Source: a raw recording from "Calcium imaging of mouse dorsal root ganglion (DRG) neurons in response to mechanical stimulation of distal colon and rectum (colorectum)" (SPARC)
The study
The authors stimulate the distal colon and rectum (colorectum), still attached to its ganglia ex vivo, with distension, mucosal shear and chemicals, and image DRG neurons to map the afferents that respond.

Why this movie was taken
It is one of many routine recordings, collected by ganglion and stimulus; nobody chose it for what it shows. It films the L6 ganglion of a 15.7-week female, saline group. VGLUT2 sensory neurons express GCaMP6f (brighter when calcium rises). The stimulus, read from the file name, is probably graded distension (steps from 15 to 60 mmHg); onset times are not recorded. 'lyr3' may mean a focal layer. Top panel: widefield fluorescence, reduced in size. Bottom: same field, aligned, each spot's rise over its baseline relative to its surroundings (black none, white 4%), lightly smoothed; it hides whole-field changes, and focus shifts, movement or debris can light it up. Rings or crescents are probably dust. 175 frames over about 35 s (timing from this mouse's other recordings), one in 12 kept, so brief events can be missed. Scale not recorded. Only a small share of the neurons serve the colon.

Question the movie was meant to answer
Do any neurons in this ganglion change their calcium signal during the recording, and if so where and when?

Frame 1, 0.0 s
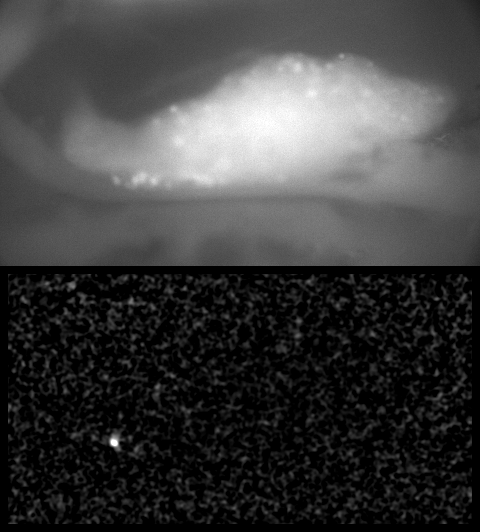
The L6 ganglion holds the cell bodies of sensory neurons whose axons run out to pelvic targets, including the colorectum, and centrally to the spinal cord. Each soma sits on a side branch of its axon. When stretch opens mechanically gated channels in endings in the gut wall, spikes travel inward and usually invade the soma, where voltage-gated calcium channels open and GCaMP6f brightens within a fraction of a second, then fades more slowly as calcium is cleared. The probable distension steps should therefore reveal the few colonic afferents, with low-threshold cells joining first and high-threshold ones at more noxious pressures.

At the start, nearly all the ganglion is quiet. Individual VGLUT2 neurons stand out along its margins, while the middle glows diffusely from overlapping, out-of-focus cells; this resting brightness reflects indicator content and depth as much as calcium. One neuron is the exception: at the tip of the row of bright somata along the lower edge, a single compact cell is already above its own baseline while its neighbours are not. That isolation favours real activity over a focus shift. With no onset time, it could be firing spontaneously, answering an early stimulus, or recovering from earlier activity.

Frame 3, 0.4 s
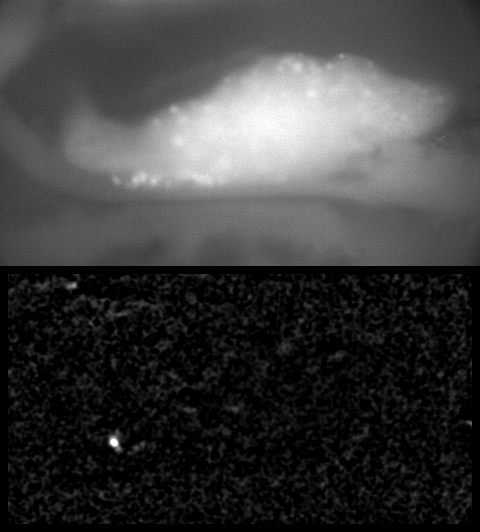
The same lone neuron at the tip of the lower row keeps its calcium raised through this interval, while no other soma clearly joins it. Its brightness over its surroundings stays about 9% above its resting level, with no visible fade. In a published preparation of this kind, GCaMP6f in DRG somata usually takes 1 to 2 s to return after firing (PMC6513768), so a hold of 0.4 s does not by itself prove that the cell is still spiking: it may be firing, or only beginning to clear the load from an earlier burst. The map saturates at 4%, so it hides changes above that level.

The neighbouring somata in the row show only a faint patch, too weak to call recruitment. Faint streaks have also appeared in tissue beyond the ganglion, where there are no DRG somata. The ganglion itself is not measurably displaced here, so the active cell's signal is not produced by movement, and the streaks and the weak patch are best left as background. Nothing here marks a stimulus onset.

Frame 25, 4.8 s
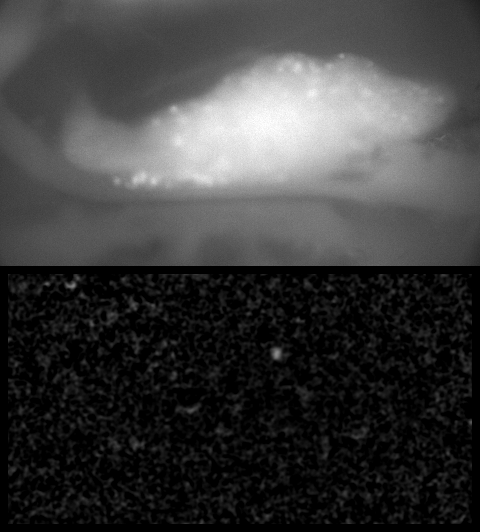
The lone neuron at the tip of the lower row fires once more and then clears its calcium. Its fluorescence steps up from about 9% to 12% over its resting level between 0.4 and 0.8 s, then falls steadily with a time constant of about 1.3 s, so the saturated map only appears to hold until about 1.4 s. The spot is weak by 2.6 s and near background by 4.8 s. Recovery at this speed matches the 1 to 2 s reported for GCaMP6f in DRG somata of a similar preparation (PMC6513768), so the cell has stopped or nearly stopped firing while pumps and mitochondria remove the load.

A second neuron becomes active inside the ganglion below the upper-margin cluster. A compact spot appears at about 3.2 s and climbs to a peak near 4.6 s, still below saturation, with a rise of only about 3%. Single spikes in that preparation usually give more than 3% (PMC6513768), so a few spikes, blurred by depth, would be enough. The tissue is still throughout, so a focus shift is an unlikely cause. Its neighbours stay quiet. With no movement or group recruitment to mark a stimulus, both cells are probably firing spontaneously.

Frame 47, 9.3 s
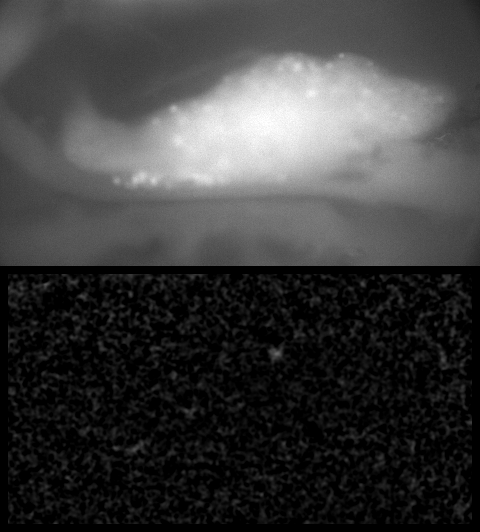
The ganglion is pulled slightly and held from about 6.4 s, which is probably the first distension step reaching it through the attached nerve. In two other distension recordings of this ganglion the tissue makes four held shifts of about 5 s each, while a shear recording holds a single shift for 22 s, so the movement follows the stimulus.

The second neuron, below the upper-margin cluster, fires in separate bouts, which revises my reading of one continuous climb. Its signal falls from 4.8 s to near background by about 7 s, then returns at the same spot at 8.4 s and 9.3 s, weaker than before. Since its first bout came before any movement and faded across the onset, this cell is not clearly driven by the step.

At the tapered end, away from the lower row, a faint compact spot begins near 7.4 s, about a second after the pull, and has not gone by 9.3 s. It could be a low-threshold afferent starting to respond, but the soma lies near the ganglion's edge, where a small shift could also brighten it. The first neuron stays at baseline, and no group of cells joins in.

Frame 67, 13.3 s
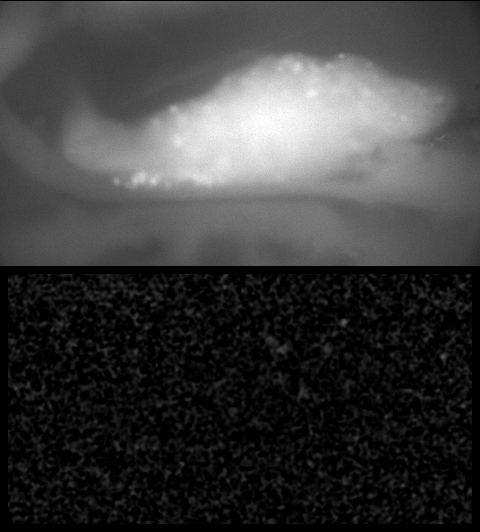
A small bright neuron on the upper margin fires briefly, the clearest event of this interval. Its spot rises from 10.7 s, peaks at 11.3 s at nearly 4% over baseline, is almost gone by 12.1 s, and returns more weakly at 13.1 s. Other bright somata change by less than about 1% at the first event, which favours real calcium entry over edge flicker. A few spikes followed by about a second of clearance would fit.

The slight pull on the ganglion ends near 11.3 s. As it is released, the first neuron, at the tip of the lower row, gives a small transient: absent at 11.1 s, clear at 11.5 to 11.9 s and fading by 12.5 s. One or two spikes would fit, and release of the gut wall could evoke them, but the release also moves the tissue and a neighbouring patch lights faintly, so this is only probable.

At the tapered end the weak compact spot is strongest at 9.7 s and falls away by about 12.3 s, roughly following the pull. The second neuron fades from 9.9 s. Near 13.1 s the tissue begins to shift again, probably the second step. Activity stays sparse.

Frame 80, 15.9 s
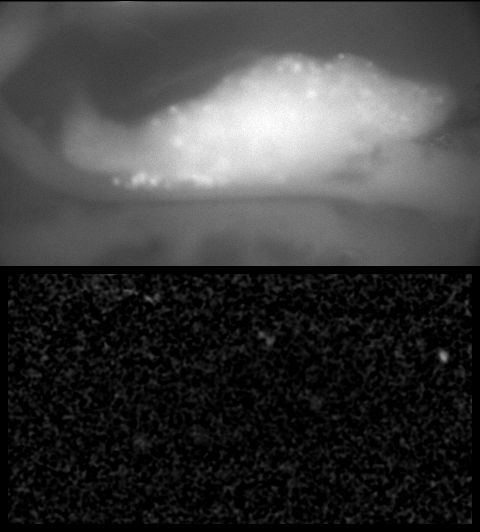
A third neuron, at the tapered end of the ganglion away from the lower row, is probably firing during the second pull on the tissue. Its compact signal lies where the weak spot was strongest at 9.7 s. It is weak at 13.3 s, climbs steadily and peaks near 15.1 s at roughly 4% over baseline, without dropping out. The tissue began to shift at about 13.1 s and then holds, while the signal goes on climbing, so displacement alone explains it poorly. A rise over two seconds suggests repeated spikes adding calcium faster than the soma clears it, as expected of an afferent driven by a held stretch. The edge position and the thin streak in tissue beyond the ganglion keep some doubt.

The upper-margin neuron gives another brief, compact transient at 14.7 to 15.3 s and is quiet again by 15.9 s. A separate spot brightens from 13.5 s, peaks near 14.9 s and then breaks into patches by 15.9 s. It lies nearer the upper-margin cluster than the second neuron does, so it is not that cell firing again. Its changing shape makes it a doubtful neuron. The first neuron stays quiet, and no group recruitment is visible.

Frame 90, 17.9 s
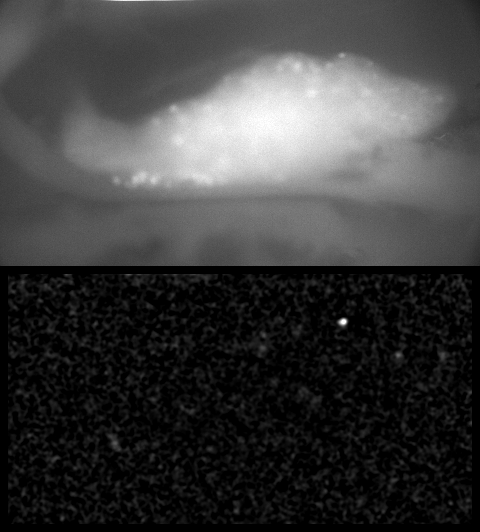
The small upper-margin neuron that gave brief transients at about 11.3, 13.1 and 15 s is now firing repeatedly. Its signal is clear by 16.5 to 16.9 s, bright from 17.3 s and at the top of the map by 17.9 s, a rise of about 7% over baseline. The growth over more than a second fits spikes arriving faster than the soma can clear calcium. Other bright somata change by less than about 1% meanwhile, and the same cell fires strongly in another recording of this ganglion while the tissue is nearly still, so real activity is much likelier than the edge flicker I suspected. Most of the climb comes late in the second pull on the tissue, which lets go at 17.7 to 17.9 s.

The third neuron, at the tapered end, fades from about 16.3 s and is weak by 17.3 s, before the tissue is released. A decline during a held stretch would suit an adapting afferent, though slight drift could contribute. A neighbour inward of it flickers weakly. The two cells differ in timing, so this is not synchronous recruitment, but both are active within the probable second distension step.

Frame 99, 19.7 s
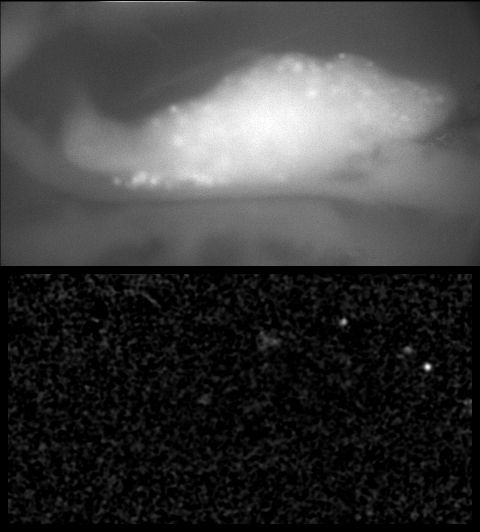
A fourth neuron, in the tapered end just inward of the third, starts to fire as the tissue is pulled for the third time. The displacement begins at about 19.5 s. The cell's signal is faint at 19.3 s and strong by 19.5 to 19.7 s, reaching about 4% over baseline, whereas nearby somata change little. The near-coincidence suggests an afferent answering the onset of a stronger distension step, having been silent during the two earlier pulls; only a few samples show it, so it needs to persist.

The upper-margin neuron clears its calcium after its burst, from bright at 18.1 s to weak by 19.1 s, then fires again at 19.5 to 19.7 s. Its fall takes about a second, as GCaMP6f decay should. The first neuron, at the tip of the lower row, gives a small brief rise at about 18.1 s, just after the second pull ended, as it did after the first. This could be firing evoked by release, but the tissue is moving then and the rise is small.

A patch inward of the third neuron also brightens by 19.5 s as the tissue moves, so it is less secure.

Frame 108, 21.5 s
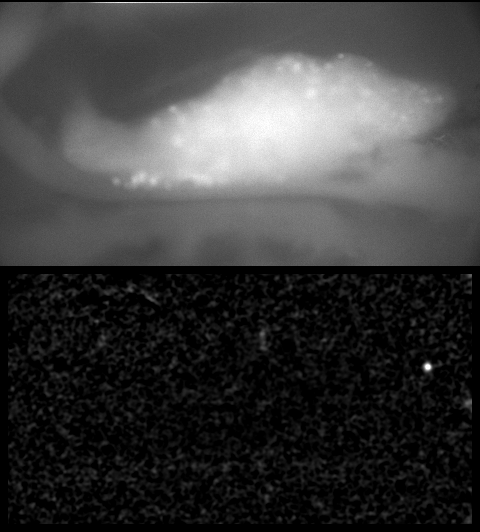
The fourth neuron, in the tapered end, fires in two bouts here. Its fluorescence reaches nearly 5% over baseline at 19.9 s, falls to about 2% by 20.5 s, then steps back up within one or two samples and reaches over 6% by 21.1 s, still bright at 21.5 s. A pause in spiking would let pumps lower calcium, and a new group of spikes reopens voltage-gated channels and restores it. The signal has the persistence I asked for and stays at one place throughout, so a real soma is now well supported.

The tissue remains pulled through this interval, probably the third distension step, and the dip does not match any release of it. The cell therefore seems to fire irregularly while the gut is stretched rather than at a fixed rate.

The upper-margin neuron fades by about 20.5 s and the weak patch inward of the fourth cell by 21.5 s, and neither returns with it, so the joint brightening at 19.7 s was not lasting recruitment. The patch near the second neuron stays faint and changes shape, favouring wobble there. One sustained active cell makes a distension response plausible but not proven.

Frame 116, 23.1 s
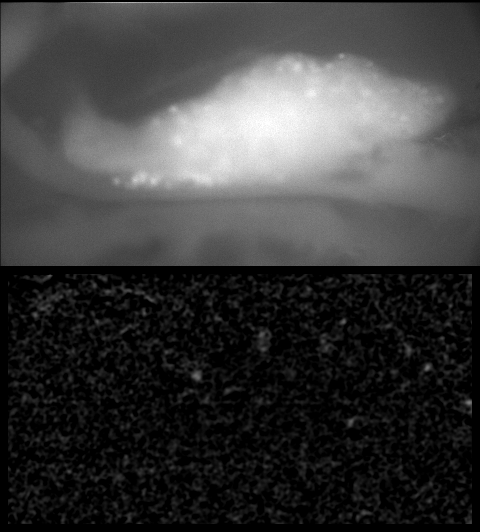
The fourth neuron, in the tapered end, stops or sharply slows its firing and clears its calcium. Its signal is still bright at 21.7 s, then falls to a faint remnant by 22.9 to 23.1 s, about the second or two that GCaMP6f needs to recover in DRG somata of a similar preparation (PMC6513768). The tissue is still pulled throughout, so the cell falls silent before the probable third distension step ends. That fits an afferent that adapts to a held stretch. It also means the brightness is not simply a product of displacement, since the displacement persists while the cell fades.

The upper-margin neuron gives a compact, brief rise from 22.7 to 23.1 s at its usual place, probably another spike or two. A compact spot inside the ganglion, just in from the upper flank on the lower-row side, is faint at 22.9 s and clearer at 23.1 s. It could be a fifth neuron starting to fire. However, weaker patches elsewhere appear at the same time, so part of this brightening could be a slight focus shift, and it is not yet evidence of recruitment by distension.

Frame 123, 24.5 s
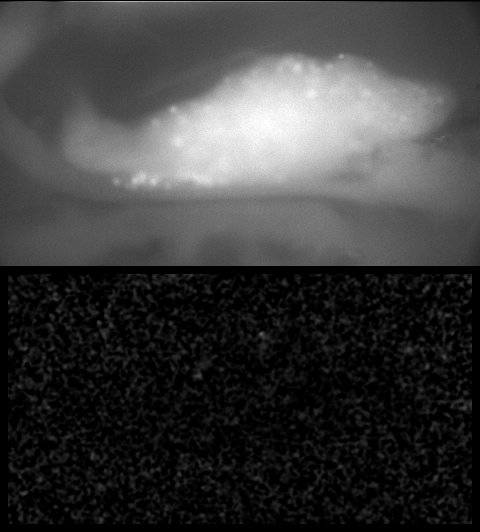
The probable fifth neuron, just inside the upper flank, gives a brief calcium rise and then clears it. Its compact signal strengthens from 23.1 to 23.3 s, holds to 23.9 s at about 3% over baseline, weakens by 24.1 s and is near background by 24.5 s. A spike or two, followed by pumping and buffering, would give this time course with GCaMP6f. The upper-margin neuron fires again too, with a compact peak near 23.7 to 23.9 s.

The pull on the tissue increases slightly at about 23.9 s and lets go at 24.3 to 24.5 s, probably the end of the third distension step. The fifth site is already bright before that increase, which favours a real transient, but its fade overlaps the release and no distinct resting soma marks it, so movement remains a serious alternative. The patch near the second neuron changes shape and fades with the release, as a shift would make it.

The fourth neuron's remnant is lost early in the interval and does not recover. The ganglion ends nearly quiet, with no sustained group recruitment.

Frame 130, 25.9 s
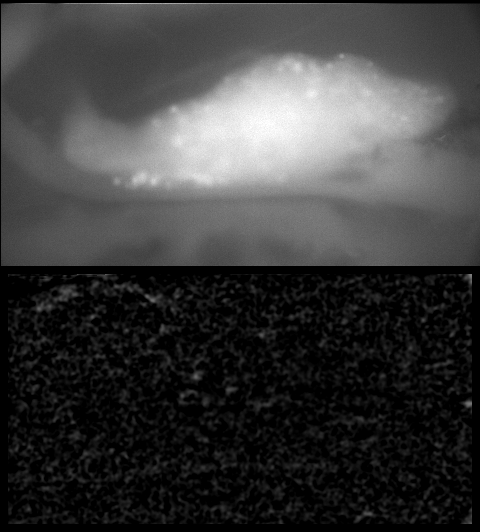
The fourth neuron, in the tapered end, fires one brief event just after the tissue is released. Its compact signal is near background at 24.5 s, jumps by about 3% at 24.7 s, peaks by 24.9 s and is nearly gone by 25.9 s. The spot sits exactly where the fourth neuron fired before, so this is that cell again and not a new recruit. In a similar preparation single spikes usually give more than 3% (PMC6513768), so one spike or a few would be enough, and the fall over about a second matches GCaMP6f recovery. The event follows the end of the third pull by only a few tenths of a second, so it may be a response to release of the gut wall, but a single late spike could also be spontaneous.

The fifth neuron's site brightens weakly at 25.7 s and is still visible at 25.9 s, and the second neuron's site flickers at 25.3 to 25.7 s. The tissue is moving at that time, so neither is good evidence of firing. By 25.9 s the whole preparation has begun a fourth shift, lighting tissue without DRG somata.

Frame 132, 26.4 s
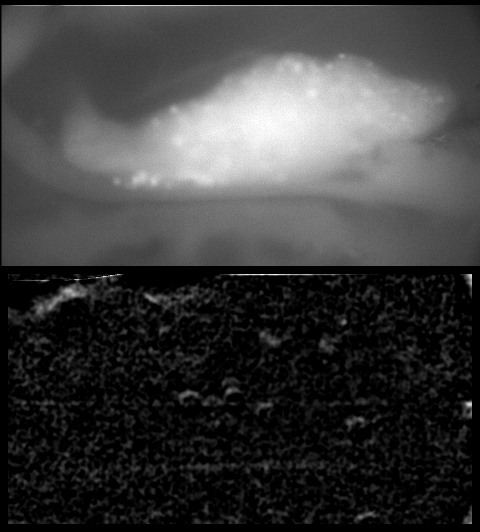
The ganglion is being displaced bodily for the fourth time and by far the most strongly, and no neuron shows a convincing new calcium rise. The movement starts at about 25.9 s, some 6.4 s after the previous one. Two other distension recordings of this ganglion show the same series of four growing shifts, so this is probably the highest pressure step, pulling on the ganglion through the attached nerve. A chance gut contraction or handling would not repeat with that timing.

Between 25.9 and 26.1 s several sites brighten together and then hold to 26.4 s. They include patches near the upper-margin cluster, tissue without DRG somata, and crescents in the middle of the ganglion. The crescents are probably fixed dust that no longer lines up with the shifted tissue, not neurons.

The small upper-margin neuron also shows a compact spot at its usual place at 26.1 and 26.4 s. A spike or two at the onset of stretch could produce it, but because it starts with the shift it is only possible firing. The fifth neuron's site fades as the displacement grows, which clearance or the shift could explain. No colonic afferent is clearly recruited within the first half second.

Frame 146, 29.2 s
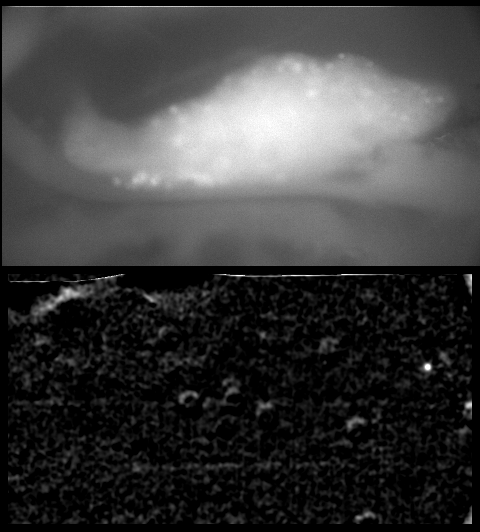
The fourth neuron, in the tapered end, fires again during the strongest pull on the tissue. Its signal is at baseline at 27.0 to 27.2 s, jumps by about 3% at 27.4 s, is nearly cleared by 28.4 s, then climbs in steps from 28.6 s to more than 6% over baseline and saturation of the map at 29.2 s. A spike or two followed by a faster train, adding calcium before the soma can clear it, would fit. The spot is at the fourth neuron's site, so one cell has now fired under both the third and the fourth pull.

The displacement does not explain the change: the dust crescents and the streak outside the ganglion were already near full strength by 26.4 s, a second before this cell's first jump. The delay of one to three seconds is long for a response to stretch onset, so gradual stretch of the wall, a tug on the axon or spontaneous firing all remain possible.

The third neuron's site, nearer the tip, brightens weakly and diffusely through the interval, and the first neuron's site shows a faint rise near 28 s. With the tissue displaced, neither is secure. The upper-margin neuron has fallen silent.

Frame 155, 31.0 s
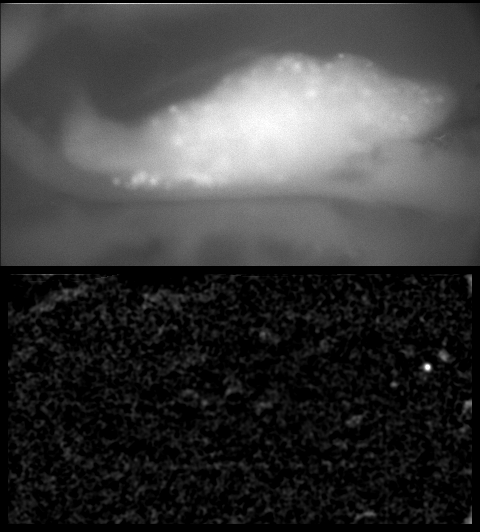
The fourth neuron, in the tapered end, keeps firing, pauses briefly, and then fires again as the tissue is let go. Its fluorescence stays between about 5 and 7% over baseline to 30.2 s, falls to under 4% by 30.8 s, and jumps back above 6% at 31.0 s. The saturated map shows this only as a slightly smaller spot. A soma that loses nearly half its signal in half a second must be refilled by spikes to hold a high level, so continued firing explains the plateau better than slow clearance.

The pull holds to about 30.8 s and largely reverses by 31.0 s, when the dust crescents and the streak outside the ganglion almost disappear. The neuron is bright through that reversal, strong support for real calcium. Its last rise coincides with the release, as its brief event after the third pull nearly did, so release may excite it too.

The third neuron's site, nearer the tip, becomes clearer to about 30.6 s and remains as a dimmer spot after the tissue settles, so it may also be firing at a low rate. A fainter spot inward of the pair grows from 30.4 s. Two or three neighbours active together would suit a probable high-pressure step.

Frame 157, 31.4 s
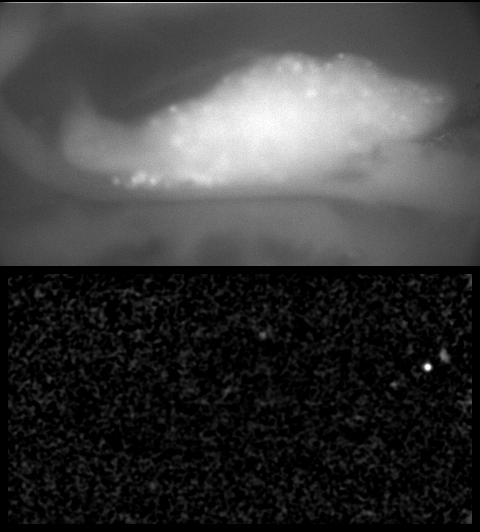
The fourth neuron, in the tapered end, still holds a high calcium load of about 6% over baseline after the tissue has settled. The dust crescents and outside streak have sunk into the background by 31.4 s, while this soma stays bright and compact, which further supports real activity. With recovery taking only about a second in these cells, the load must have been topped up by spikes at or just after the release.

The third neuron's site, nearer the tip, also outlasts the movement, which favours a weaker calcium rise of its own. Its signal is now elongated, so a small residual misalignment at the ganglion's edge or two overlapping somata are possible. The fainter spot inward of the pair also persists at nearly unchanged strength after the settling, so a weak third responder, with a rise of about 2%, cannot be dismissed. A faint spot farther along, inside the upper flank, is too weak to call firing. Activity therefore stays local to the tapered end, with no broad recruitment.

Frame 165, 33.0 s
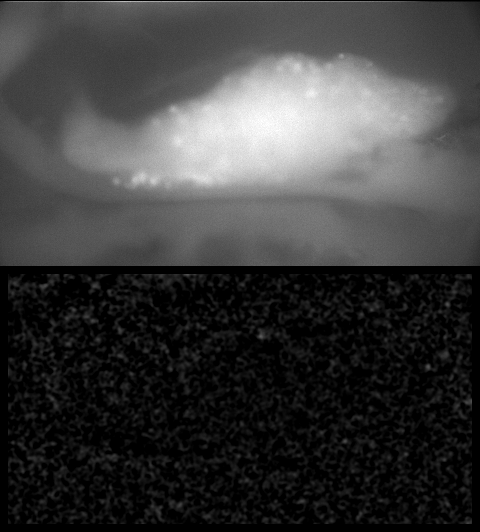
The fourth neuron, in the tapered end, stops or sharply slows its firing and clears its calcium after the strongest pull has ended. Its fluorescence falls from about 6% over baseline at 31.4 s to a faint trace by 33.0 s, with a time constant near 0.9 s. The dust crescents and outside streak do not return during this fall, so a real transient remains the best reading. A soma that clears this fast could not have stayed bright for more than two seconds without new spikes, so the earlier plateau was continued firing. Silence following the release by less than a second is what a distension-driven afferent should show, though one trial cannot prove the link.

The third neuron's site, nearer the tip, fades over the same second and is weak by about 32.6 s; a small calcium load would clear this way, but its elongated shape still allows residual misalignment. The weak spot inward of the pair lasts to about 32 s and then falls away. The fifth neuron's site only flickers, too little to call firing. The ganglion is nearly quiet again.

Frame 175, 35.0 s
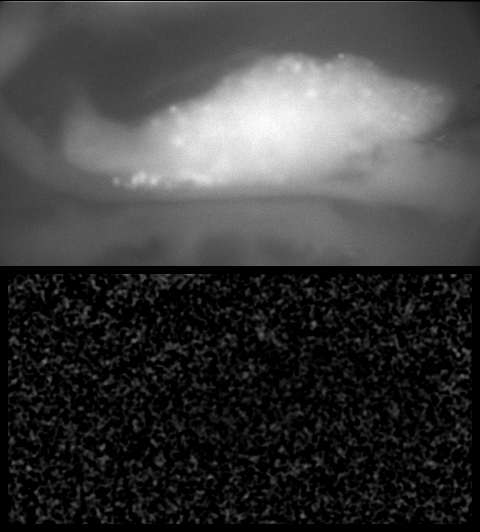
The ganglion ends at rest, with no neuron showing a convincing new calcium rise. The fourth neuron finishes clearing its load: a faint trace remains at 33.0 to 33.6 s and is lost in the background by about 34.2 s, so the slow tail of recovery is over and the cell has not fired detectably again. The upper-margin neuron's site gives one faint flicker near 33.5 s, too weak and off-centre to call firing. The fifth neuron's site carries only a faint patch that changes shape. The grain that rises everywhere at 35.0 s, inside and outside the ganglion, is noise rather than activity.

Over the whole recording, the first neuron's early load, the upper-margin neuron's repeated transients and the fourth neuron's firing are the most convincing calcium events, with the second and third neurons probable and the others doubtful. The fourth neuron was silent under the two weaker pulls on the tissue and fired under the two stronger ones and near their release, the pattern of a high-threshold colonic afferent. The first two neurons were active before any pull, so some of the firing here is spontaneous.

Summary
Each DRG soma reports traffic in its own axon. Spikes from peripheral endings invade the cell body, voltage-gated channels admit calcium and GCaMP6f brightens, then pumps and buffers restore baseline in a second or two. In this L6 ganglion nearly all VGLUT2 neurons showed no detectable change. The tissue, however, was pulled and released four times, at about 6.4 to 11.3, 13.0 to 17.8, 19.4 to 24.4 and 25.8 to 30.9 s, each time farther. Other distension recordings of this ganglion repeat the pattern, and a published protocol for such preparations uses four 5 s pressure steps (PMC6513768), so these are probably the distension steps. The first neuron, at the tip of the lower row, and the second, inside the ganglion, were active before the first pull. The upper-margin neuron gave repeated brief transients from 10.7 to about 26 s, strongest at 17.9 s. The third neuron, near the tip of the tapered end, rose weakly with the first, second and fourth pulls. The fourth neuron, just inward of it, was silent until 19.3 s, then fired during the third and fourth pulls and cleared by about 34 s.

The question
Yes, a few neurons change their calcium signal. The lower-row neuron starts high, rises again to 0.8 s and decays by 4.8 s, with small later rises at about 11.7 and 18.1 s. The second neuron peaks at 4.6 s and again near 8.4 and 9.3 s. The upper-margin neuron peaks at about 11.3, 13.1, 15, 17.9, 19.7 and 22.9 to 23.9 s. The fourth neuron rises at 19.3 to 23.1, 24.7 to 25.5 and 27.4 to 34 s, by up to about 7%, always at one spot, and is the clearest. The third neuron is probable, and the fifth and other faint sites are doubtful because they are weak or change with movement. Stimulus times are inferred from the tissue's movement, not recorded, and sparse sampling may have missed brief events.

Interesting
First, the fourth neuron behaved like a high-threshold afferent: silent under the two weaker pulls, active under the two stronger. It started within about 0.2 s of the third pull but 1.5 s or more into the fourth. Its site also lit in a shear recording, some 18 s after the tissue first moved, so spontaneous bursts are not excluded. Confidence in a distension response is moderate. Repeating the steps in random order, with pressure recorded beside every frame, would test it.

Second, its signal climbed in steps of about 3%, the size reported for single spikes in such a preparation (PMC6513768), and decayed with a time constant near 0.9 s. The plateaus may therefore need only a few spikes per second, with pauses near 20.5 and 30.8 s. Confidence is moderate. The full frame rate, or a simultaneous electrode, could count the spikes.

Third, small rises followed release: the first neuron after the first two pulls, the fourth near the end of the last two. Endings may respond as the wall relaxes, or a moving nerve may be tugged. Confidence is low, since movement also alters brightness. Moving the nerve with the colon empty would separate these.

